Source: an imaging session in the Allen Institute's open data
# A motor cortex neuron that could have won its task at rest

A mouse was asked to earn water by raising the activity of one neuron in its motor cortex. It succeeded on 94 of 106 trials, which looks like skilled control. But this neuron was already among the busiest in the field when there was no task, and it became quieter once the task began. Its resting activity alone would have won about as many trials. Its largest outbursts during the task came after the water had been delivered, when they could only delay the next trial.

The neuron keeps company with a set of cells that are active when the mouth is idle and quieten during licking. Around them, other ensembles divide each trial into waiting, reaching for the spout, drinking and stopping. One of these responds more than ten times as strongly when the mouse licks at a spout that has not quite arrived as when it licks the spout between trials. The session suggests that a neuron's existing habits can largely decide what a brain–computer interface gets out of it.

## The circuit and the task

The cells are excitatory neurons in layer 2/3 of primary motor cortex, 150 µm deep, in a field about 0.8 mm across. They carried the slow calcium indicator GCaMP6s and were imaged 30 times a second in a head-fixed, 100-day-old female mouse. Activity is given as ΔF/F, the rise in fluorescence relative to baseline, so that 1 is roughly a doubling. Of 518 identified cell bodies, 280 had activity clearly above noise, and the counts below refer to these.

Each trial began with the water spout pulling away and a tone. Whenever one chosen cell, the conditioned neuron, was brighter than a threshold, the spout moved back towards the mouth. If it arrived within 10 seconds, a lick released water. After a reward, the next trial could not start until the neuron had gone quiet. The task lasted 21 minutes and was made harder twice. At trial 18 the rise above threshold needed for full spout speed was doubled, and at trial 69 it grew by a further 30%. About five minutes of rest were recorded beforehand and three and a half afterwards. The first rest followed 19 minutes of optical stimulation of cells.

From other work, mice usually learn this task within tens of trials, and the conditioned neuron, deliberately picked from the most active cells, increases its activity more than most of its neighbours (Daie and colleagues, bioRxiv preprint, 2026). The measurements that follow come from one session in one mouse, whose earlier training is not known.

## The conditioned neuron quietened when the task began

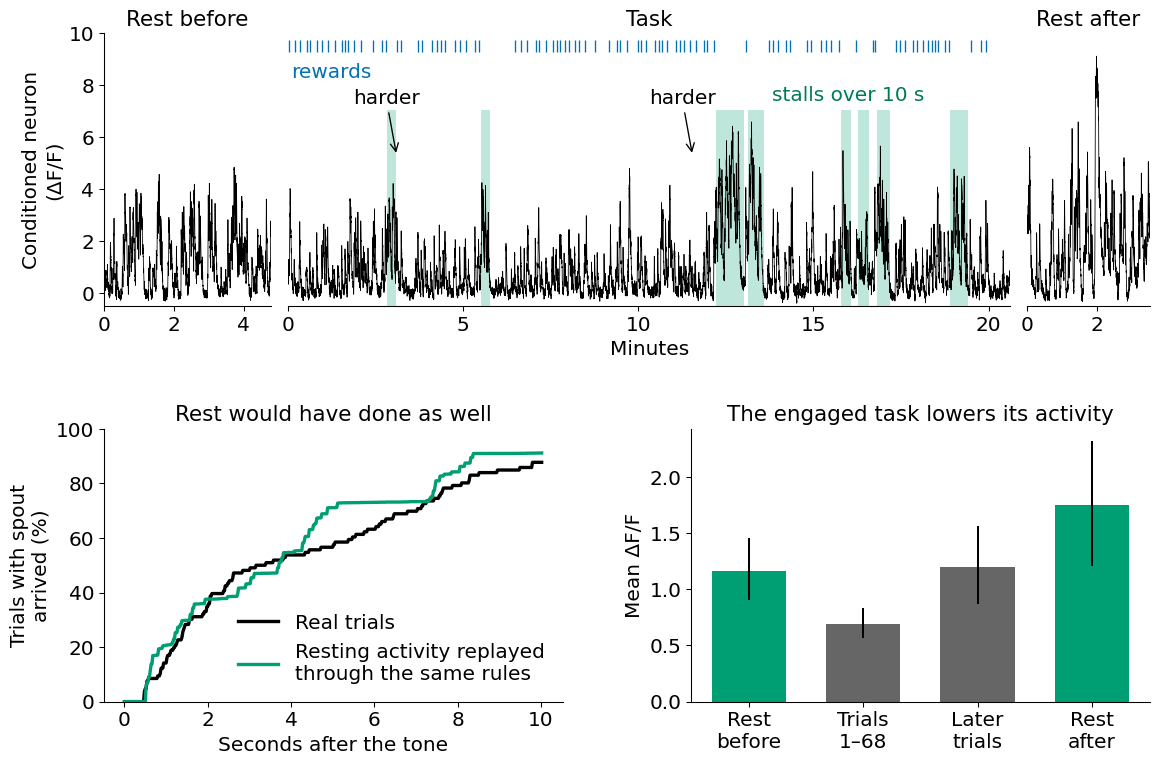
At rest before the task, the conditioned neuron was the sixth most active of the 280 cells, with a mean ΔF/F of 1.16. Over the first 68 trials its mean was 0.69, about 40% lower. It climbed back to 1.20 in the remaining trials, mostly through long outbursts between them, and stayed high in the rest that followed (the error bars in the figure are 95% intervals). A cell picked for being active might simply have been caught on a good stretch, but the second rest period argues against that. There its mean was 1.75, or 1.24 after allowing for an unexplained 29% brightening of the image.

The neuron quietened during licking. When the mouse licked the spout between trials, with no new water on offer, its signal fell by 0.68 within about a second. At equally active moments without licking it did not fall. Licking is not the whole story, however, since the neuron averaged only 0.57 in the lick-free parts of the first 68 trials.

It also had steady partners. It rose and fell with a group of 21 cells, here called idle cells, whose signal drops by about two thirds during drinking. The correlation was 0.44 in the first rest, 0.28 in the task and 0.57 in the second rest. Its resting relationships with all its neighbours predicted part of its task activity (correlation about 0.3, against at most 0.15 by chance). Unlike the neuron, the idle cells were on average no quieter in the task than in the rest before it.

One possible explanation for the partnership is a shared input that is withdrawn, or overridden by inhibition, when the mouth moves. There is a precedent in a deeper layer. Some layer 5 motor cortex neurons fire less during movement because the large voltage fluctuations of quiet wakefulness subside (Schiemann and colleagues, Cell Reports, 2015). Whether the same happens here is untested.

## Its resting activity was enough to win

The threshold was set during the first rest, at a level the resting neuron exceeded about 60% of the time. Played through a reconstruction of the task's rules, that resting activity would have brought the spout in on 91% of trials, and on half of all trials within 3.7 seconds. The real figures were 89% and 3.3 seconds. Rest would have earned 4.2 rewards a minute, and the mouse earned 4.6. The reconstruction reproduces the outcome of 101 of the 106 real trials, although the rest period is only long enough for about 23 imagined ones.

There was little sign that the neuron was being trained. In the second before reward, its ΔF/F was 1.11 in the first 17 trials, 1.18 in the next 25 and 1.07 in the next 26, though the rule itself partly fixes this level. Its trend over those trials lay at the 40th percentile of the population. In the published study, the typical conditioned neuron lay at the 86th over the first 40 trials, but a quarter lay below the 15th.

Some evidence points the other way. After the first increase in difficulty, success fell from 17 of 17 trials to 18 of 25, then recovered to 25 of 26 with no easing of the rules. The neuron also gave a small response to the start of a trial, about 0.27 in ΔF/F. However, that response did not grow with practice, and trials did not become reliably faster during the recovery. Its activity before reward reached 1.52 in the final block, which puts its trend over the whole session at the 95th percentile, but by then the harder rule demanded more.

Learning cannot be excluded, but none is needed to explain the success rate. A plausible reason is that a neuron which already wins nine trials in ten leaves reward little to select for.

## Late in the session, its bursts stalled the task

Usually the neuron quietened promptly after a drink, and the median extra wait for the next trial was 0.3 seconds. On eight occasions it kept bursting for more than 10 seconds, once for 49. Six of these stalls came after the twelfth minute. Waiting for the neuron took up 16% of the time in the first 68 trials (27% in the first 17) and 38% thereafter. The reward rate fell from 5.8 a minute in trials 43 to 68 to 3.8 afterwards, even though 34 of the last 38 trials succeeded.

The way the other 279 cells changed during long stalls resembled the way they changed at rest, with a correlation of 0.60. Much of this is expected whenever trials and drinking stop, since ordinary lick-free pauses between trials gave about 0.45. Idle cells were no more active in stalls than in those pauses, and in four of the stalls the mouse licked a dozen times or more. A shift of the wider circuit towards rest is therefore only weakly supported. The surrounding mesh of axons and dendrites was about 4% dimmer, so stray light from it cannot account for the bursts.

Waning thirst is one guess at the cause. Licks in the three seconds after a reward numbered about 13 in the first block, 16 in mid-session and 11 in the final block. Yet a short drink did not predict a long stall on the same trial, and the stalls multiplied soon after the second increase in difficulty. Daie and colleagues also saw waits lengthen as conditioned neurons became more active with learning. Satiety and a response to the harder rule cannot be separated here.

## Ensembles hand the trial from one to the next

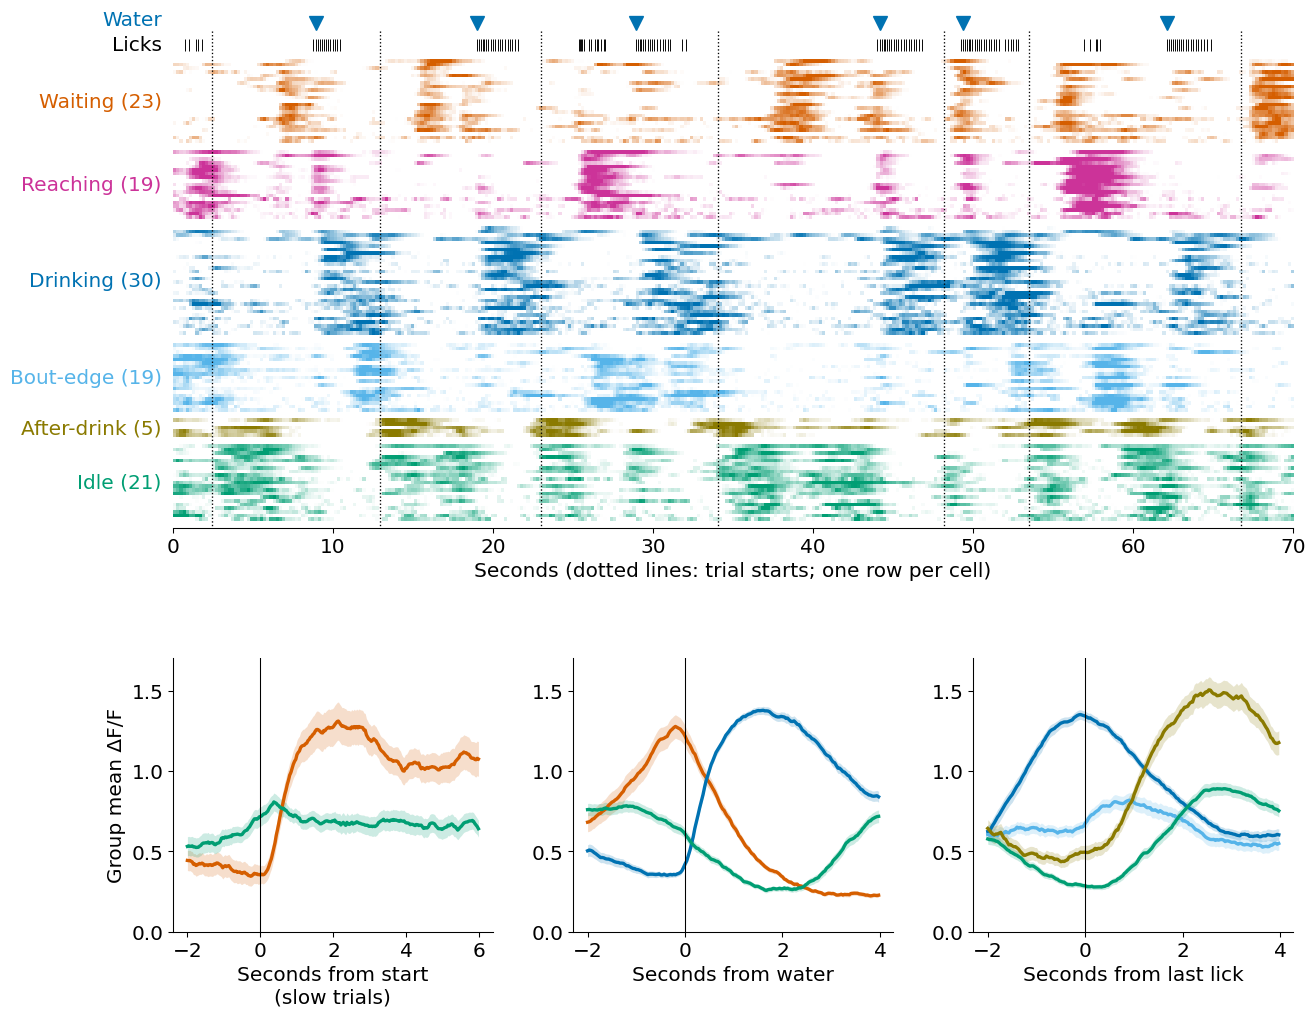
Of the 280 cells, 197 (70%) changed their activity at trial start or reward by more than expected from time-shifted records. Reward and drinking suppressed 91 cells and excited 73. Grouped only by when they were active together, 117 cells formed the six ensembles shown above, named for the behaviour they accompany. Groups found in half of the recording held together in the other half. Pairs within them correlated at 0.2 to 0.4, against 0.01 for an average pair.

The 23 waiting cells came on after the spout withdrew, reaching half height in about 0.6 seconds. On slow trials their signal rose from about 0.4 to 1.3. They fired in repeated bursts, and their average had declined only to 1.07 after five to six seconds. They shut off when water came. They were not simply timing the interval since the last reward. About six seconds after a reward their signal was 1.10 if a new trial had begun and 0.31 if it had been held up.

Nineteen reaching cells flashed briefly with the first licks, and 30 drinking cells then took over, peaking 1.6 seconds after the water. Another 19, the bout-edge cells, were active as a drink began, dipped during steady drinking and rose again modestly within a second of the last lick. Five after-drink cells and the idle cells peaked last, about 2.5 seconds after licking stopped. The slow indicator stretches all these delays.

The waiting cells look like the natural carriers of an effort to move the spout, but their response said nothing about how quickly it would arrive (correlation −0.02). They were about as active on misses as on hits, 1.05 against 1.13. They may reflect expectation, or a posture or whisker movement that goes with it. In a different task, a go tone reaches motor cortex through the midbrain and thalamus and rapidly switches its activity pattern (Inagaki and colleagues, Cell, 2022). A similar input could start this sequence, with feedback from the mouth advancing it.

## One ensemble singles out licks at a spout that has not arrived

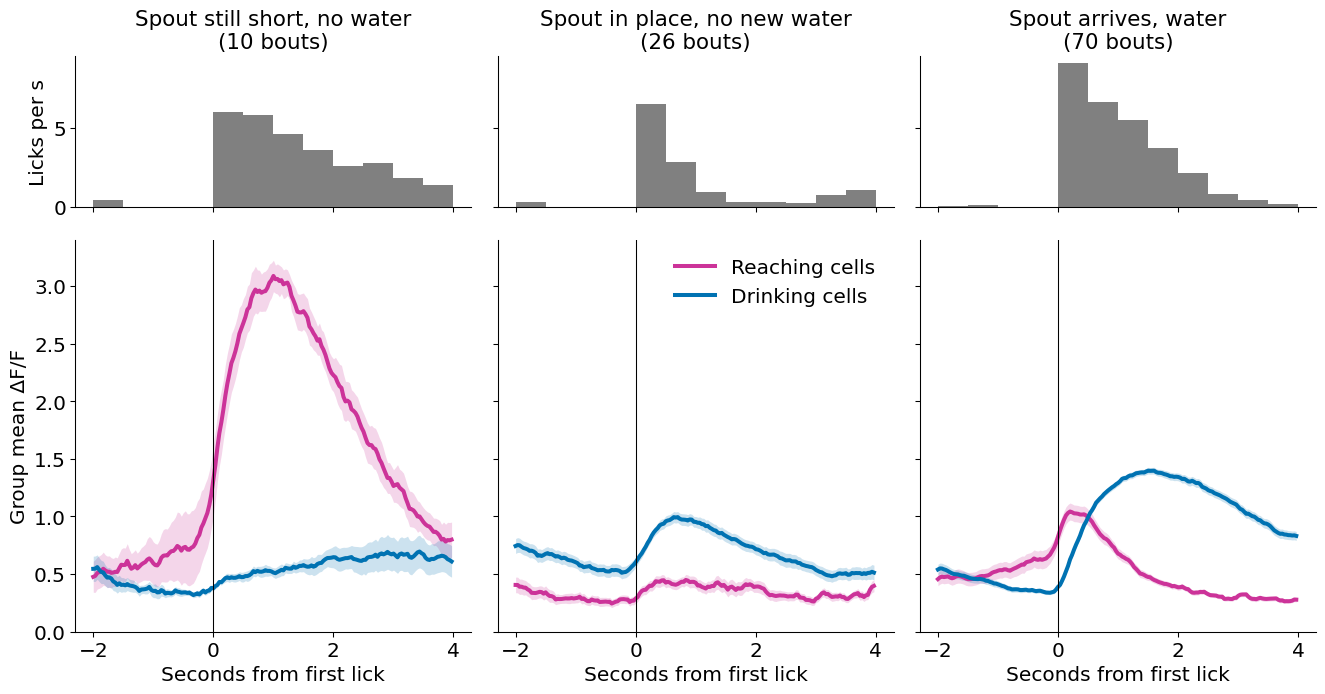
Sometimes the mouse licked too early, touching the spout while it was still short of the reward position. In ten such bouts the reaching cells rose by 2.35 in ΔF/F. In 26 bouts of licking between trials, with the spout in place and no new water, they rose by 0.13. The two sets did not overlap: the weakest response to an early bout exceeded the strongest response between trials. Fifteen of the 19 cells showed the preference individually. The population as a whole identified the kind of bout correctly in 35 of 36 cases, each held out in turn.

Lack of water does not explain this, since none arrived during either response, measured about a second after the first lick. Nor does the amount of licking. Among bouts with at least five licks in the first second, the responses were 2.42 and 0.17. Promptly rewarded bouts began with even faster licking, but drove only a brief response that had sunk to 0.29 over the same interval. The drinking cells had the opposite preference, rising by 0.15 for early licks, 0.34 for licks between trials and 0.78 with water.

The tongue and jaw region of motor cortex is known to encode the direction of licking (Mayrhofer and colleagues, Neuron, 2019). The simplest reading here is that these cells encode how far the tongue and jaw must stretch, or the bracing that goes with it. Six of their 38 large events came with no spout contact at all, and all six fell within trials, as expected if the tongue sometimes reached and missed. The tongue's path was not measured, so eager anticipation remains possible, as does touch, since in the published apparatus a pole on the approaching spout meets the whiskers.

## At rest the licking ensembles vanish, but one opposition remains

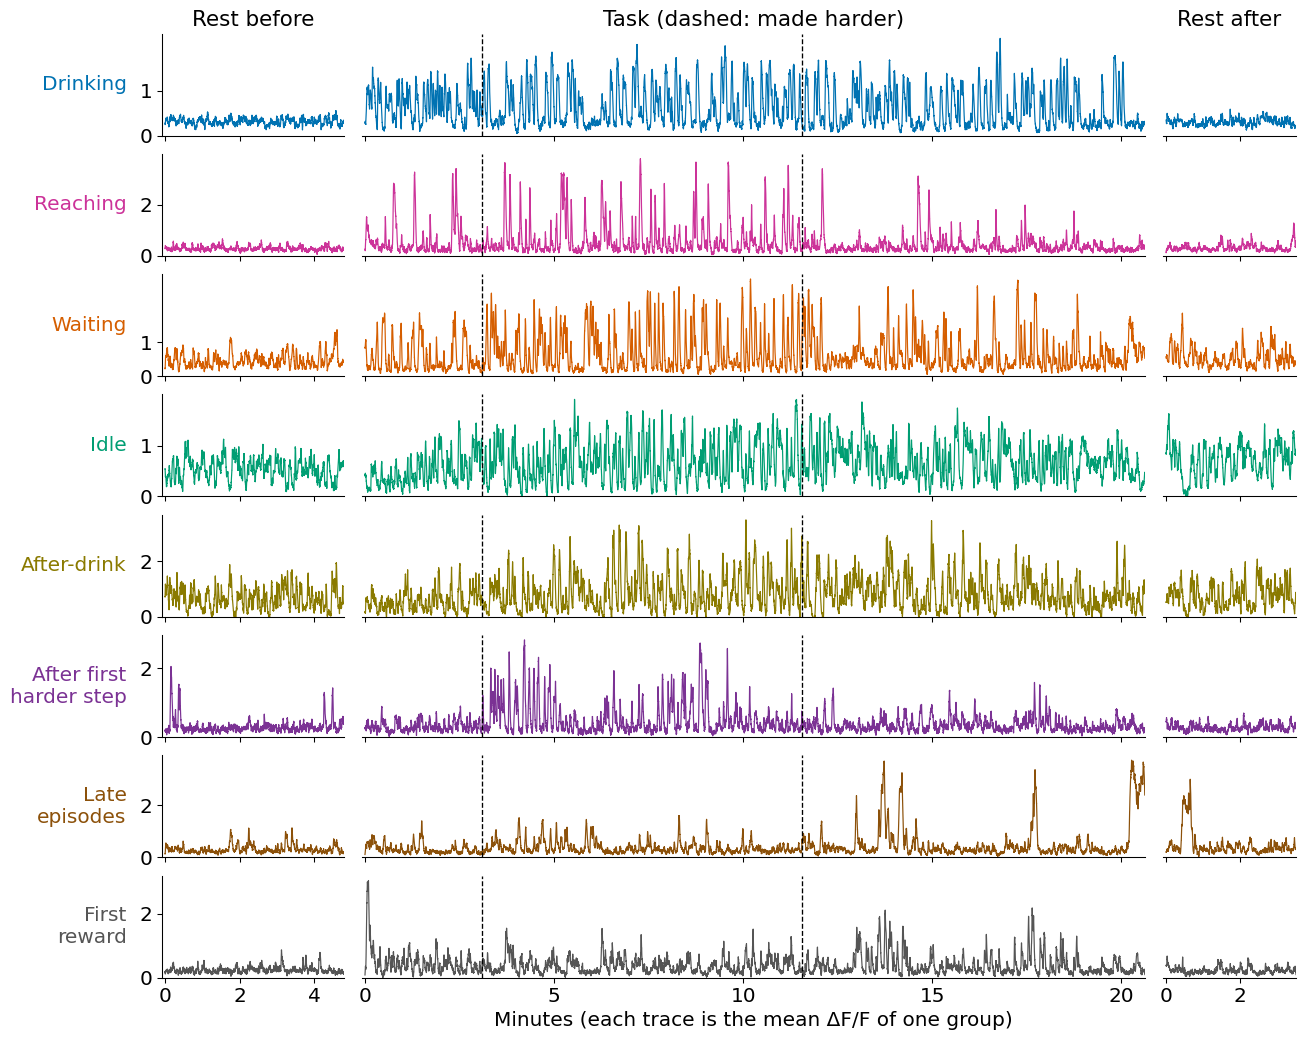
The reaching, drinking and bout-edge cells were strongly active for 6 to 8% of the task, but for only about 1% of either rest period or less. With so little activity left, correlations within these groups fell from 0.34–0.47 to 0.01–0.04. They showed no evident joint reactivation after 94 rewards, although brief, weak events could have escaped detection. Across all cells, the pattern of who is active with whom was similar between five-minute stretches of the task (0.50 to 0.72) and less so between the two rests (0.34). It was quite different between task and rest (0.08 to 0.15).

What carried over was a seesaw between the idle cells and the waiting cells. The two groups were anticorrelated before the task (−0.56), weakly during it (−0.13) and again afterwards (−0.30). At rest the conditioned neuron sat on the idle side, correlating with the waiting cells at −0.30 before and −0.31 after, beyond the values for time-shifted traces. Its weaker opposition in the task (−0.16) came from the stalls, when its own bursts held off the trials that recruit the waiting cells. Within trials the two were essentially unrelated (0.06).

These observations suggest two kinds of grouping. The licking ensembles probably cohere because a movement or its sensory feedback drives their members together. The seesaw probably follows something that keeps fluctuating without a task, such as alertness or small movements. Mutual inhibition through local interneurons could sharpen it, but correlations cannot establish that.

## Other cells changed as the session went on

While the conditioned neuron's trial-start response stayed put, the waiting cells' signal after the tone doubled, from 0.66 in the first ten or so trials to 1.33 in trials 46 to 68. Twenty of the 23 cells increased. The five after-drink cells, which are active just before the next trial, grew from 0.61 to 1.48, and the idle cells' mean rose from about 0.3 to 0.9. The drinking response changed much less, from 1.11 to 1.29, and baseline brightness stayed within about 5%, so optical drift is an unlikely cause. Daie and colleagues found that learning-related changes in connectivity are concentrated in cells active before the trial, which makes the after-drink cells interesting. Here, though, their activity did not predict a faster trial. The growth could equally reflect a mouse settling into a routine.

Three further groups, picked out after the fact, had unusual histories. Nine cells were almost unresponsive during the 17 easy trials. They switched on at the start of trial 20, which went on to be the first miss, and over twelve trials their signal after the tone averaged 1.50, up from 0.35. They faded, returned for trials 43 to 57 and faded again. They came on before any failure, ignored the second increase in difficulty and had burst together a few times at rest, so they are not a general error signal. One guess is that they accompany a movement the mouse tried for a while and later abandoned.

Eleven cells gave their largest response to the first reward of the session. It fell from 2.4 to 1.0 to 0.5 over the first three rewards, and 0.5 was typical thereafter. This resembles rapid habituation, but responses of up to 1.7 returned late in the session, which fits bouts of arousal better than novelty alone.

Thirteen other cells were mostly quiet for 13 minutes and then erupted together five times, for between 1 and 23 seconds, and once more after the task. The conditioned neuron averaged about 0.3 during the five task episodes, against 0.45 in ordinary trials, and only 0.1 during the later one. Grooming or fidgeting would fit, and might be another activity that quietens this cell.

## What the session can and cannot say

Licks were the only movements available, so "idle" means only not licking. Stillness itself was not observed, and unseen movements could underlie any of the ensembles. Simple optical explanations fare poorly. Different groups moved in opposite directions at the same moment, and members of a group shared almost none of the frame-to-frame noise expected of one cell counted twice. The conditioned neuron's partnerships held whether or not surrounding fluorescence was subtracted.

Within those limits, this patch of layer 2/3 tracked the phases of getting a drink in fine detail, and the interface was attached to a cell that needed no task to be busy. A high success rate showed that the neuron was active often enough. It did not show that the mouse had learned to command it.

